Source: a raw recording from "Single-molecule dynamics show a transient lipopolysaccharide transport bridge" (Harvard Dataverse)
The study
The authors film single molecules of the lipopolysaccharide (LPS) transport machine in bacteria (inferred to be live Escherichia coli), labelling one subunit at a time (LptA, B, C, D or E). These proteins carry LPS from the inner to the outer membrane; LptA is the periplasmic subunit.

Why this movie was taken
It is one of many recordings, made at 0.1 s per frame for tracking, so that the motion of the subunits can be compared. Cells are untreated; no stimulus is recorded. Yellow to white: LptA carrying a fluorescent label (tag and dye not stated), seen by TIRF, which lights only the side of each cell next to the coverslip. Blue: cell bodies from one inverted phase-contrast still taken about 26 s earlier and repeated in every frame, so it cannot show change and may be slightly offset. 150 frames, 0.10 s apart, 0 to 15.2 s: the start of a 51 s recording. Spot-rich 30.7 µm crop, 0.080 µm per pixel, lightly smoothed, static background subtracted, fixed contrast (brightest objects saturate), no bleach or drift correction. Spots may also vanish by bleaching, blinking or leaving the lit zone; some may be dye on the glass.

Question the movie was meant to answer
How do individual LptA spots behave over time: do they move or stay in place, where relative to the cell bodies, and for how long are they visible?

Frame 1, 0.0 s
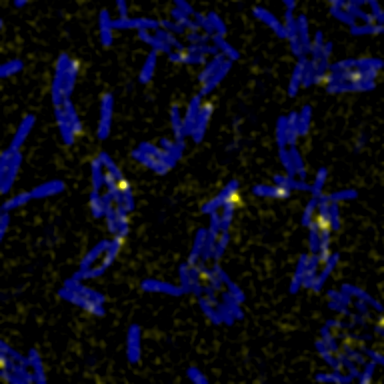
These rod-shaped bacteria, probably E. coli, must keep supplying LPS to the outer leaflet of their outer membrane. In current models, the inner-membrane ABC transporter LptB2FG uses ATP to extract LPS and pass it to LptC. LptA, a soluble periplasmic protein, then links LptC to LptD/E in the outer membrane, forming a bridge along which LPS slides.

LptA's motion should therefore report its binding state. Free in the periplasm, it would probably cross about a micrometre within one 0.1 s frame and smear out. Held in a bridge and tethered to slow-moving LptD/E, it should stay a compact spot until it unbinds, bleaches or blinks.

At the start, labelled LptA is sparse: several cells or clusters carry one or a few compact spots, while many cells show none. The strongest lie along a cell flank in the left-hand chain, beside the upper end of the central chain and within the right-hand chain; another sits near one end of a short rod. Their compactness fits slow or anchored LptA, but one frame cannot establish that. Edge positions suit an envelope protein, although the earlier cell image may be offset. The brightest spots could hold several molecules, or be dye on the glass. Faint haze in some cells could be mobile LptA or autofluorescence.

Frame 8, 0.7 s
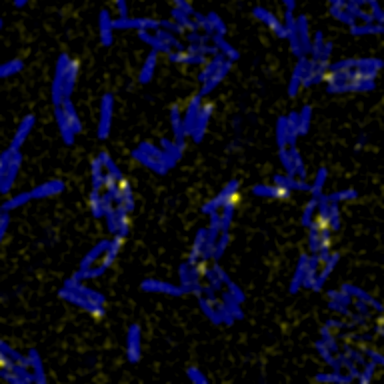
LptA appears to be in at least two states: a held population, and one that is mobile or only briefly detectable. The strongest spots, on the left-hand chain's flank, beside the upper end of the central chain, at the short rod's end and in the right-hand chain, stay within about a spot's width for 0.7 s. Free periplasmic LptA would probably have explored much of a cell by then, so this supports the earlier reading of anchoring, probably in LptC-to-LptD/E bridges, though dye stuck to the glass would also stay still.

Weaker signals turn over faster. In the right-hand chain, a compact spot appears below the bright one between 0.2 and 0.4 s, then holds its place to 0.7 s while dimming. This could be diffusing LptA captured by a bridge, but a dye unblinking or entering the lit zone would look the same. In the lower central cluster, a spot fades by 0.5–0.6 s; another appears about 0.7 µm away at 0.7 s, and whether they are the same molecule is unclear. At the far end of the lowest cells in the left-hand chain, LptA goes from undetectable to one of the clearer compact spots within a single frame at 0.7 s.

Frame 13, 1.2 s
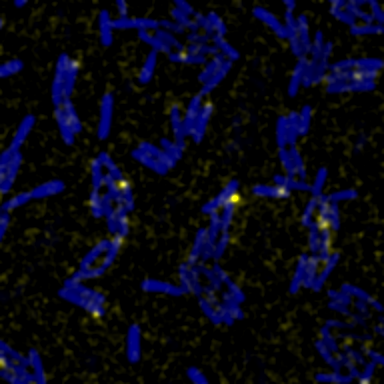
The two LptA populations separate further. The held molecules persist: the spots on the left-hand chain's flank, beside the upper central chain, at the short rod's end and in the right-hand chain remain within about a spot's width, now for 1.2 s. Their brightness fluctuates, but they show no net travel, as expected if LptA is bound to something slow. The newcomer at the far end of the left-hand chain's lowest cells, seen since 0.7 s, also stays put, as a fresh capture would.

Other signals are brief. The lower central spot is gone by 0.8 s, so it never showed a lasting stop there. A spot at the inner end of the upper-right bundle of cells fades over 0.8–0.9 s, and one in the compact cluster below the V-shaped cells is distinct only at 0.9 s. In the right-hand chain, the second spot fades, and another appears about 1.6 µm away, near the junction with the lower cells, at 1.0–1.1 s. The two are faintly visible together at 1.0 s and the gap may cross a cell boundary, so this is not one molecule moving. These may be short captures of diffusing LptA, but blinking, bleaching or leaving the lit zone would look similar.

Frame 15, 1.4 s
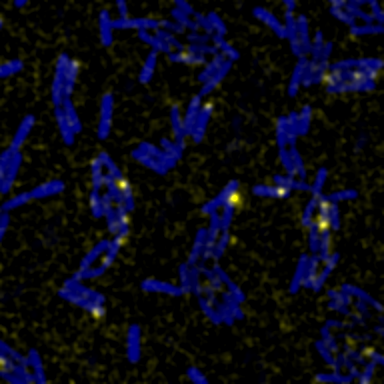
LptA keeps sampling the envelope around the stable population: new compact signals appear within one or two frames, without visible paths leading to them. The four strongest spots still show no net travel at 1.4 s, and those at the short rod's end and in the right-hand chain brighten in place, which could be dye fluctuation or movement within the lit zone rather than more LptA arriving.

In the left-hand chain, LptA stays at the junction above the paired, bowed cells and at the far end of the lowest cells. Between the bowed cells a weak glow present from the start only fluctuates, so nothing new has docked there. In the right-hand chain, a spot becomes compact about 1.5 µm above the bright one at 1.3 s and holds at 1.4 s. In the lower-right cluster, a spot appears at 1.3 s and holds position at 1.4 s, whereas one in the lower central cluster is distinct only at 1.3 s. Fast-diffusing LptA, too blurred to detect, may become visible when captured by a bridge, some captures ending quickly; unblinking dye fits equally well.

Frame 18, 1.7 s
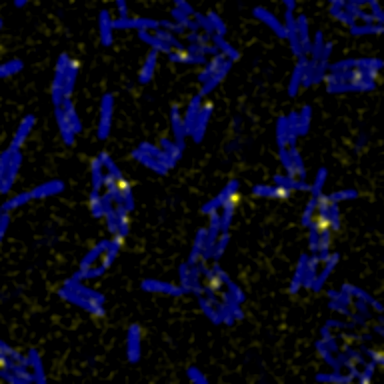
LptA is lost from one of its longer-held sites while another molecule may be slowing down. At the far end of the lowest cells in the left-hand chain, LptA holds position through 1.6 s, then falls to faint haze by 1.7 s without travelling away. So abrupt a loss suggests one or very few labelled molecules, but release from a bridge into fast diffusion and dye bleaching or blinking would look alike.

In the lower central cluster, a broad, weak signal at 1.6 s becomes a compact spot at 1.7 s. This is what capture of a mobile LptA might look like, but a single compact frame cannot exclude unblinking or entry into the lit zone.

The four strongest spots still show no net travel at 1.7 s, and LptA also stays at the left-hand chain's junction. The signal above the bright spot in the right-hand chain fades gradually into haze, while one beside the middle of the central chain is gone by 1.5 s.

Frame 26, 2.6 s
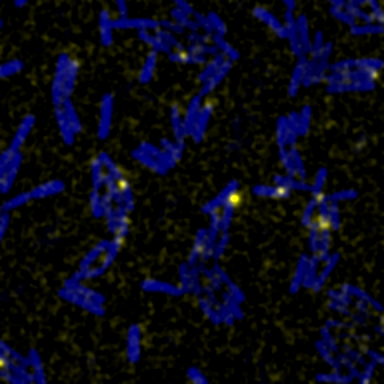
LptA stays held at the strongest sites, but the spot beside the upper central chain falls to about 60% of its brightness from 1.9 to 2.2 s, then returns in place to its full level by 2.4 s. It never reaches background, so more than one label probably sits there, with one blinking, leaving the lit zone or being released and replaced.

The possible capture in the lower central cluster was not sustained: the compact spot of 1.7 s is haze by 1.8 s, so any stop was brief. In the upper-right bundle, LptA near the middle and at the inner end is lost by 2.4 s, while the outer-end spot strengthens. At the top of the right-hand chain, where several cells meet, LptA becomes compact at 2.4 s and holds to 2.6 s. This is about 0.7 µm from the spot seen at 1.3–1.6 s, so it is a newly occupied site rather than the old one returning.

At the far end of the lowest left-hand cells, weak LptA signal returns at 2.0–2.2 s before fading, favouring blinking or rebinding over a single permanent bleach at 1.7 s.

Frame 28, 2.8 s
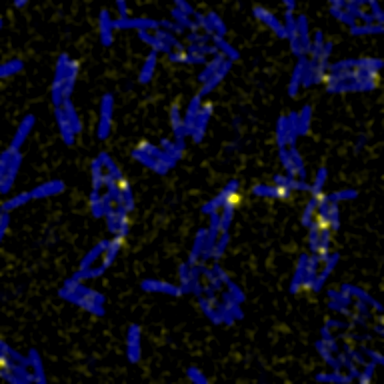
LptA signal becomes compact at several sites within one or two frames, while the strongest sites keep theirs in place, so held and short-lived signals still coexist. In the right-hand chain, weak, spread signal near the junction with the lower cells at 2.7 s gives way to a compact spot at 2.8 s, about 1 µm above where one flashed at 1.0–1.1 s. A mobile LptA slowing as it binds a bridge would look like this, but so would a dye recovering or entering the lit zone. At the top of the same chain, the site occupied since 2.4 s stays bright. LptA also becomes compact at one end of the cluster beside the left-hand chain at 2.8 s.

At the inner end of the upper-right bundle, LptA signal returns faintly at 2.7 s and compactly at 2.8 s, so its loss by 2.4 s was not final; blinking or rebinding could explain that. The outer-end signal dims and broadens at 2.8 s.

In the middle of the central chain, a weak spot spreads along the cell at 2.7 s and is gone by 2.8 s, possibly LptA released into faster motion, though the signal is near background.

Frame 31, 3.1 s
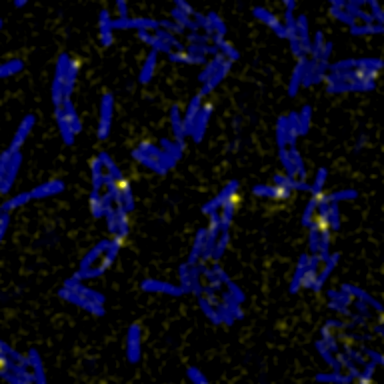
LptA's brief states show most clearly in the lower cells of the right-hand chain, where its signal alternates between spread and compact. A weak patch at their far end becomes haze across roughly half a micrometre at 2.9 s, a compact spot at 3.0 s and haze again at 3.1 s. A mobile LptA pausing for about one frame would do this, though several molecules or noise near background could too. The spot at the junction above them, compact at 2.8 s, is still there at 3.0 s and gone by 3.1 s, so any capture there lasted about 0.3 s. LptA at the end of the cluster beside the left-hand chain follows the same course, present from 2.8 to 3.0 s.

In the V-shaped cluster, LptA flashes at the tip of one arm at 2.9 s only, while the other arm's tip keeps its spot throughout. In the upper-right bundle, the inner-end signal is lost by 3.0 s; at 3.1 s a second spot appears about 1.1 µm inward of the outer-end one. Both are visible together, so this is another molecule and not a hop.

The four strongest spots show no net travel at 3.1 s, consistent with bridge anchoring or stuck dye.

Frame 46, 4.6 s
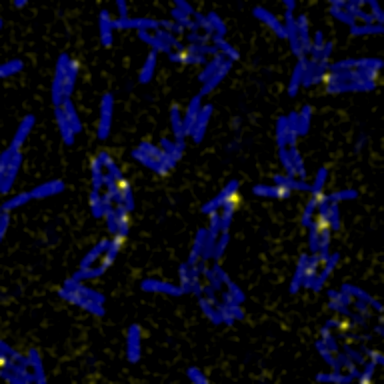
LptA now shows an intermediate behaviour: it is held for about a second after a small shift. On the lower edge of the compact cluster below the V-shaped cells, a spot is absent at 3.3 s, weak at 3.5 s and bright at 3.6 s. It lies about 0.4 µm farther along one frame later, then stays nearly in place, flickering and dimming, to 4.5 s. Free periplasmic LptA would probably have spread much farther, so this molecule may ride a loosely confined complex or have rebound nearby. Two different molecules could also explain the shift.

The long-held LptA at the V-shaped cluster's arm tip keeps its brightness for 4 s, then falls to background in one frame at 4.1 s. So clean a step points to one label, lost by release, bleaching or exit from the lit zone; the 4 s is a minimum for its stay, since it was already there at the start.

In the left-hand chain, the weaker LptA above the junction has held its place since the start. At the top of the right-hand chain, the site filled at 2.4 s stays occupied. New compact signals appear at the upper-right bundle's inner end by 4.3 s and in the lower-right cluster at 4.6 s. The four strongest sites still show no net travel, so anchored LptA or stuck dye remains possible.

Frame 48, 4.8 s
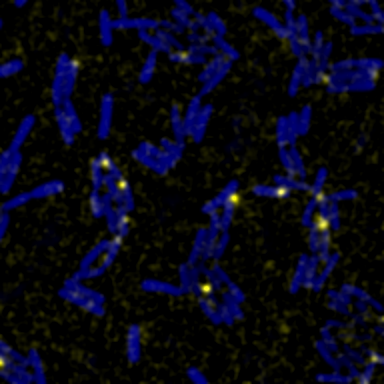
LptA keeps exchanging between detectable and undetectable states, while its four strongest sites show no net travel. In the lower central cluster, faint haze at 4.7 s gives way at 4.8 s to one of the field's brightest compact spots. This could be mobile LptA captured by a bridge, but such a sudden gain also fits unblinking or entry into the lit zone. LptA at the tip of the left-hand chain's uppermost cells appears by 4.7 s and stays in place at 4.8 s.

In the lower cells of the right-hand chain, a spot brightens, elongates and lies about 0.4 µm farther along at 4.7 s, then gives way to haze at 4.8 s. One LptA moving slowly and then released would do this, though two molecules could too.

The lower-right cluster's spot is lost by 4.7 s. The slightly shifting LptA below the V-shaped cells is also gone then, ending a visible stay of about 1 s; release or bleaching could explain either loss.

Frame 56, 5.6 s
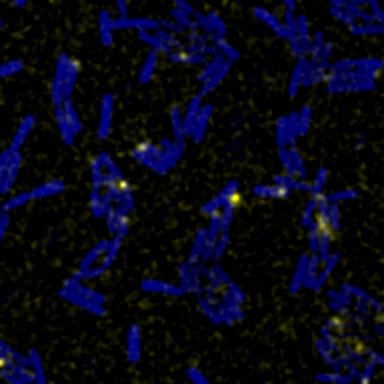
One of LptA's four long-held sites now loses part of its label. The right-hand chain's site has been a pair of spots about half a micrometre apart since the start; at 5.3–5.4 s the brighter one drops to about two-thirds of its level and stays there, while its weaker partner is unchanged. One of several labelled LptA molecules has probably bleached or been released. The signal smears over about a micrometre only in the single frame at 5.6 s, which might be a mobile molecule passing. Another LptA spot about 1.2 µm below is compact only at 5.2 s; whether it came from the same site is unclear.

LptA also leaves the left-hand chain's junction. It had been held there since the start, is near background at 5.0–5.1 s, flashes once at 5.2 s and is gone again at 5.3 s, as a blinking label or one unbinding and briefly rebinding would do.

Brief stays end without visible travel. The bright LptA in the lower central cluster dims at 4.9 s and is faint haze by 5.1 s, and LptA at the left-hand chain's tip stays strong to 5.1 s but is gone at 5.2 s. Release into fast diffusion would look like this, as would bleaching. LptA also becomes compact at the end of the cluster beside that chain at 5.6 s. The other three strongest sites hold position, with the short rod's flickering.

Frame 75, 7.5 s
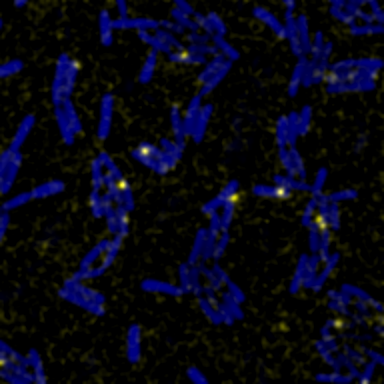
LptA gives its clearest complete stay so far at the top of the right-hand chain. The site filled at 2.4 s holds one compact spot for about 4 s, weakens at 6.5 s and is at background by 6.6 s, without travelling. So sharp an end suggests one label, lost by release or bleaching.

The chain's paired site below keeps both spots, about half a micrometre apart. Both are plain at 6.2 s and 7.5 s, and the lower one dominates at 6.5–6.9 s. One molecule hopping cannot explain the moments when both show; two or more LptA molecules, probably on neighbouring bridges, that blink or rebind would.

Beside the upper central chain, LptA mostly stays at about 60–70% of its earlier brightness from 6.6 s, close to the level of its dip at 1.9–2.2 s, as if one of at least two labels there is now usually dark or gone.

At the end of the cluster beside the left-hand chain, LptA shifts about 0.4 µm inward within a few frames by 5.9 s, then holds to 7.5 s, as if recaptured, although a second molecule could have replaced it. In the right-hand chain's lowest cells, LptA is detectable at one place from 6.6 to 7.3 s, compact at 7.0 s and otherwise hazy, then is lost. A weak signal recurring outside any cell is probably dye on the glass, so immobility alone does not prove anchoring.

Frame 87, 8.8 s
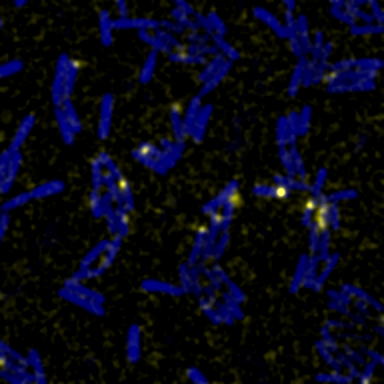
LptA becomes held at new positions while older sites stay occupied. At the upper left of the right-hand chain's multi-spot site, LptA is haze at 8.3–8.4 s, compact at 8.5 s, settles about 0.3 µm farther along by 8.6 s and is bright at 8.8 s. The original pair persists and at 8.8 s stretches along the cells for about a micrometre, so the new spot is not simply the whole old signal relocated. A mobile LptA docking on another bridge would fit, as would unblinking; the stretching suggests several molecules, some perhaps moving between nearby positions.

In the central chain, LptA appears at an inner site by 8.0 s and stays there, with varying brightness, to 8.8 s, much longer than the brief flashes. A second signal farther down is diffuse at 8.2 s and compact at 8.8 s, possibly a molecule slowing into capture.

LptA at the short rod's end becomes about 1.7 times brighter within one or two frames around 8.4 s, without moving. A step of nearly twofold is what a second label docking or unblinking at the same spot would give, though a depth change is possible. Brief states continue: the upper-right bundle's bright signal at 7.8 s spreads into haze by 8.0 s.

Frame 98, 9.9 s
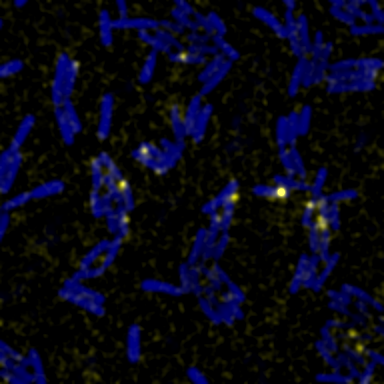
LptA's newly occupied sites prove to be longer stays, though not permanent ones. In the right-hand chain, the new upper-left signal remains in place for over 1 s, strong again at 9.4 s and weaker by 9.9 s. The original signal beside it alternates between stretched and compact, still consistent with several molecules exchanging among nearby bridges. In the central chain, the possible capture farther down blurs at 9.0 s, returns brightly at the same place at 9.4 s and is gone by 9.7 s, while the inner site persists. Such returns suggest blinking, or release and rebinding at one place.

In the lower-right cluster, LptA is compact by 9.4 s and stays put to 9.9 s. Another appears about 1.8 µm away at 9.6 s and lies about 0.5 µm nearer by 9.9 s; both show together, so this is not one hopping molecule, and the second may be moving slowly or rebinding nearby. Below the V-shaped cells, LptA reappears near its earlier edge site from 9.4 s and fades by 9.9 s. Signal at the tip of the V's other arm, seen since about 7.9 s, is largely lost by 9.2 s. The short rod's spot stays fixed at its raised brightness, so bound LptA or stuck dye remains possible there.

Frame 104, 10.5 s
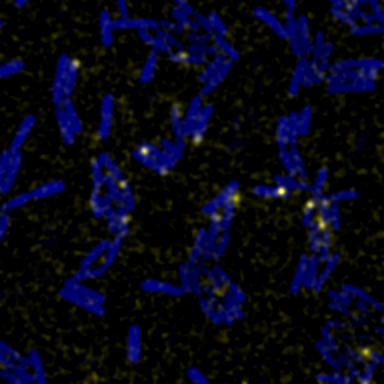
LptA at the right-hand chain's multi-spot site must now include at least four labelled molecules. The upper-left signal persists, both members of the original pair are resolved, and another on the opposite side becomes compact at 10.3 s, close to where one stopped at 1.3–1.6 s, then dims by 10.5 s. All four show in the same frame. Several bridges close together, in one or more cells, could hold them.

In the lower-right cluster, the moving LptA spot is missing at 10.0 s, and from 10.1 s a spot sits within about 0.3 µm of where that molecule first appeared, staying to 10.5 s despite a weak frame at 10.4 s. Release and recapture nearby would fit, as would a second molecule. Its neighbour blurs from 10.1 s and is lost by 10.3 s. LptA also becomes held at the lower end of the V-shaped cells by 10.3 s.

The short rod's signal drops abruptly at 10.0–10.1 s to about its level before 8.4 s. A second label that stayed for roughly 1.7 s and then left, bleached or blinked would produce both steps. The left-hand flank spot dims for one frame at 10.5 s, too recently to call a loss.

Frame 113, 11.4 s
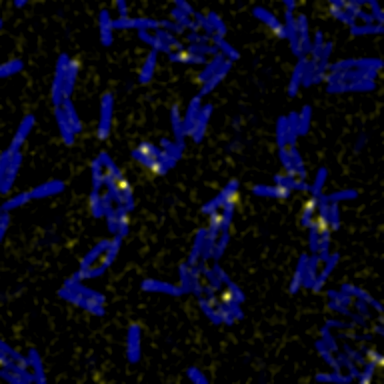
LptA at the lower central cluster now gives a clearer capture candidate. Its broad patch at 10.5 s nearly disappears at 10.6 s, then a compact spot forms about 1.1 µm away by 10.9 s and stays in place to 11.4 s, outlasting the earlier flashes there. A molecule slowing and docking on a bridge would fit, although unblinking cannot be excluded.

On the lower edge of the cluster below the V-shaped cells, LptA again behaves in between: it stays compact while shifting about 0.6 µm in roughly two steps, by 10.8 s and by 11.4 s. Slow movement of its bound complex, or brief release and rebinding nearby, could do this, as could alternating molecules.

LptA at the V-shaped cells' lower end is lost by 10.8 s, after about half a second. In the lower-right cluster, the held spot gives way at 11.4 s to two others.

The left-hand flank spot recovers at once, so its dip was blinking or a depth change. The short rod's LptA flickers between dim and moderate but never regains the raised brightness it had from 8.4 to 10.0 s. The extra label is therefore still missing, while the older one blinks or moves within the lit zone.

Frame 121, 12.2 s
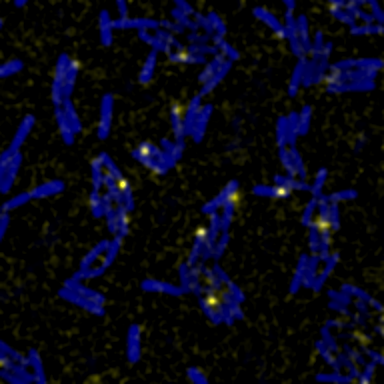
LptA in the lower central cluster goes from held to diffuse to held again, the clearest such sequence yet. The captured spot broadens at 11.6 s, gives way to haze across the cluster from 11.7 to 11.9 s, and a compact spot then forms about 1.2 µm away at 12.1 s and brightens by 12.2 s. Release from one bridge, fast diffusion and recapture at another would produce this, though the cluster holds several cells, so bleaching plus an unrelated molecule remains possible.

In the central chain, LptA's inner site, lit on and off since about 8.0 s, empties at 11.6 s. In the same frame a spot appears about 1.7 µm away at a neighbouring cell's pole and stays to 12.2 s. If these are separate cells, LptA cannot have hopped between them. The pole spot lies within about 0.3 µm of the one seen there at 8.8–9.5 s, so this place has been used before.

The right-hand chain's upper-left LptA, seen there since about 8.4 s, disappears within one frame at 12.2 s, as expected for release, blinking or bleaching of one or few molecules. The original signal beside it remains. LptA below the V-shaped cells fades by 12.1 s, and the lower-right pair is gone by 11.5 s.

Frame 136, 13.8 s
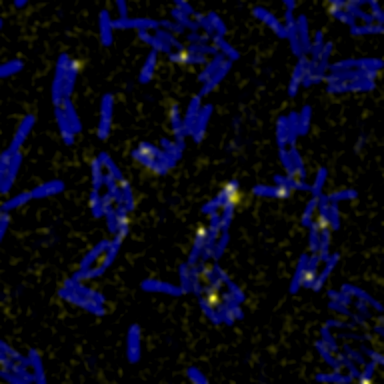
LptA at the left-hand chain's flank, held with no net travel for over 13 s, finally drops out: it is at full strength at 13.3 s and near background one frame later at 13.4 s, with only weak signal there by 13.8 s. A single step after so long a stay suggests one label, or labels lost together. A compact spot about 1 µm inward at 13.6 s only could be the released molecule pausing, but bleaching and an unrelated LptA fit equally well, and earlier one-frame dips recovered.

In the lower central cluster, LptA cycles again. The bright spot becomes haze by 12.8 s, and two spots more than 1 µm apart appear by 13.1 s. The lower one dominates at 13.8 s, within roughly 0.2 µm of its 12.2 s position. Two spots at once require at least two molecules, which weakens the earlier reading of one molecule hopping; reuse of nearby bridges, or blinking, now fits equally well.

At the upper central chain, a second LptA gives the best view yet of slow travel. It appears at the cell tip at 13.3 s, then from 13.6 s shifts about half a micrometre inward over three frames, staying compact and separate from the persistent spot. The neighbouring pole's LptA stays held. In the right-hand chain, the upper-left site relights at 12.4 s, so its loss was not final, and goes dark again by 12.9 s.

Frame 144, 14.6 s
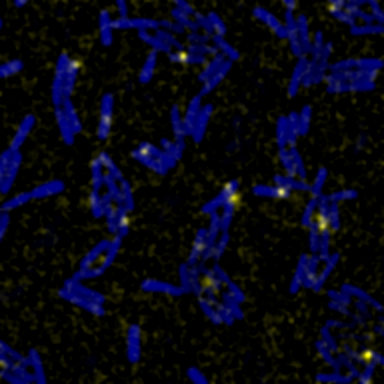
LptA switches state at several sites within single frames, again without visible paths. In the central chain, LptA at the neighbouring cell's pole, held there since 11.6 s, dims at 14.1 s and has left that position by 14.2 s; a weaker spot about 0.4 µm away shows at 14.3–14.4 s and is gone by 14.6 s. The stay of roughly 2.5 s is a lower bound on binding if the dye, rather than the bridge, failed first, and the later spot could be the same molecule rebound nearby. In the right-hand chain's lowest cells, LptA is compact in one place only from 13.6 to 13.9 s.

The lower central cluster's bright LptA turns to faint haze at 13.9 s. A broad patch then forms about 1.3 µm away by 14.6 s, possibly a molecule slowing.

In the lower-right cluster, LptA appears at 14.2 s and stays put to 14.6 s. A neighbouring spot about 1.2 µm away is clear alongside it at 14.4–14.5 s, so this is not one molecule hopping. At the upper central chain, the LptA that moved in from the tip now holds still. The right-hand chain's multi-spot LptA keeps splitting and stretching around one location, while the short rod's and upper central spots stay fixed.

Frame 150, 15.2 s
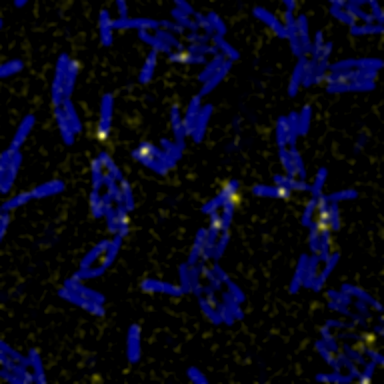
LptA gives a good capture candidate in the isolated rod above the left-hand chain, where there are no touching neighbours to confuse its path. LptA is weak and mid-cell at 14.6 s, spreads into faint haze toward the lower end, is barely detectable at 15.0 s, then becomes compact at that pole at 15.1 s and bright at 15.2 s. Fast diffusion followed by docking on a bridge would fit, though a second dye unblinking would too.

In the lower-right cluster, LptA held since 14.2 s is lost after 14.7 s, and one about 1.3 µm away holds from 14.8 s. That second place was already bright at 14.4–14.5 s, while the first spot was still lit, so these are two molecules rather than one hop. LptA becomes held in the central chain from 14.8 s, within about 0.4 µm of the inner site used from 8.0 to 11.5 s. The lower central patch stays in one place from 14.6 to 14.9 s, reappears weakly almost a micrometre away at 15.0–15.1 s and is gone by 15.2 s, as a loosely held LptA might.

The left-hand chain's flank site, empty since 13.4 s, is not refilled: LptA shows about 0.8 µm from it at 15.0–15.1 s only, while the separate spot farther down the chain holds its place as it has since the start.

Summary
In current models, inner-membrane LptB2FG uses ATP to drive LPS through LptC and a periplasmic LptA bridge to LptD/E in the outer membrane (PMC7237710, PMC9972910). Bridged LptA should move slowly, whereas free LptA should blur within one 0.1 s frame. LptA showed long-held and brief signals from 0 to 15.2 s, at a steady number of spots per frame, as expected of untreated cells. Six sites kept signal throughout with little net drift: the short rod, upper central chain, right-hand chain, top cluster's lower edge, upper-left pair's tip and a spot low in the left-hand chain. The first three probably hold several labels: the right-hand site is a pair from the start and part of its signal is lost at 5.3 s, the upper central spot drops to about 60% at 1.9–2.2 s and again from 6.6 s, and the short rod's nearly doubles from 8.4 to 10.0 s. LptA beside the left-hand chain stayed from about 5.9 s to the end.

Other stays end abruptly: a V-arm tip at 4.1 s, the left-hand junction by 5.3 s, the top of the right-hand chain at 6.5 s after about 4 s, and the left flank at 13.4 s after more than 13 s. None of these sites regained a lasting spot.

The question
Partly answered. While visible, most LptA spots stay within a spot's width, and typical displacement (about 0.08 µm) is no larger after 1 s than after 0.1 s, so it is mostly measurement error. Recordings of outer-membrane LptD and LptE, analysed the same way, give similar values, whereas two of inner-membrane LptC give about 0.16 µm over 0.5 s. Detectable LptA therefore behaves like the outer-membrane end of the machine, as expected if LptD/E holds it; few recordings were compared, and stuck dye would also look still. A few spots shift 0.4–0.6 µm while compact (3.6–3.7, 10.6–11.4 and 13.5–13.8 s). Free motion is only suggested, by haze before or after compact spots (11.6–12.2 and 14.6–15.2 s). Of 34 spots followed for 1 s or more, 32 lie on or within about 0.3 µm of cells, so stuck dye away from cells is rare, but the still image cannot place them in the envelope. Visibility ranges from one frame to over 15 s; of signals that both began and ended in the clip, about half lasted one frame, roughly one in ten reached 1 s and none reached 5 s. These are not binding times: blinking, bleaching, noise, several molecules per site and the end of the clip all distort them.

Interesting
1. LptA signal returns to the same places, as in the right-hand and central chains. Bridges might be clustered or long-lived, with LptA exchanging; confidence is low to moderate because blinking looks similar. Two-colour imaging with LptD, plus fixed cells to measure blinking, would test this.

2. Some LptA shifts in small steps, below the V-shaped cells and at the upper central tip. It may ride a confined complex or unbind and rebind nearby; confidence is low, since alternating molecules could do this. Sparser labelling, faster imaging and weakening LptA's contacts, for example with thanatin, which disrupts LptC–LptA and LptA–LptA binding (PMC7237710), would help separate these.

3. LptA becomes bright at the isolated rod's pole at 15.1–15.2 s, and several other spots sit near cell ends. Capture might favour poles, but confidence is low: a one-frame signal near this pole at 9.8 s suggests an earlier visitor, and the sample is small. Mapping many isolated cells with a simultaneous membrane stain and a free periplasmic control would test it.

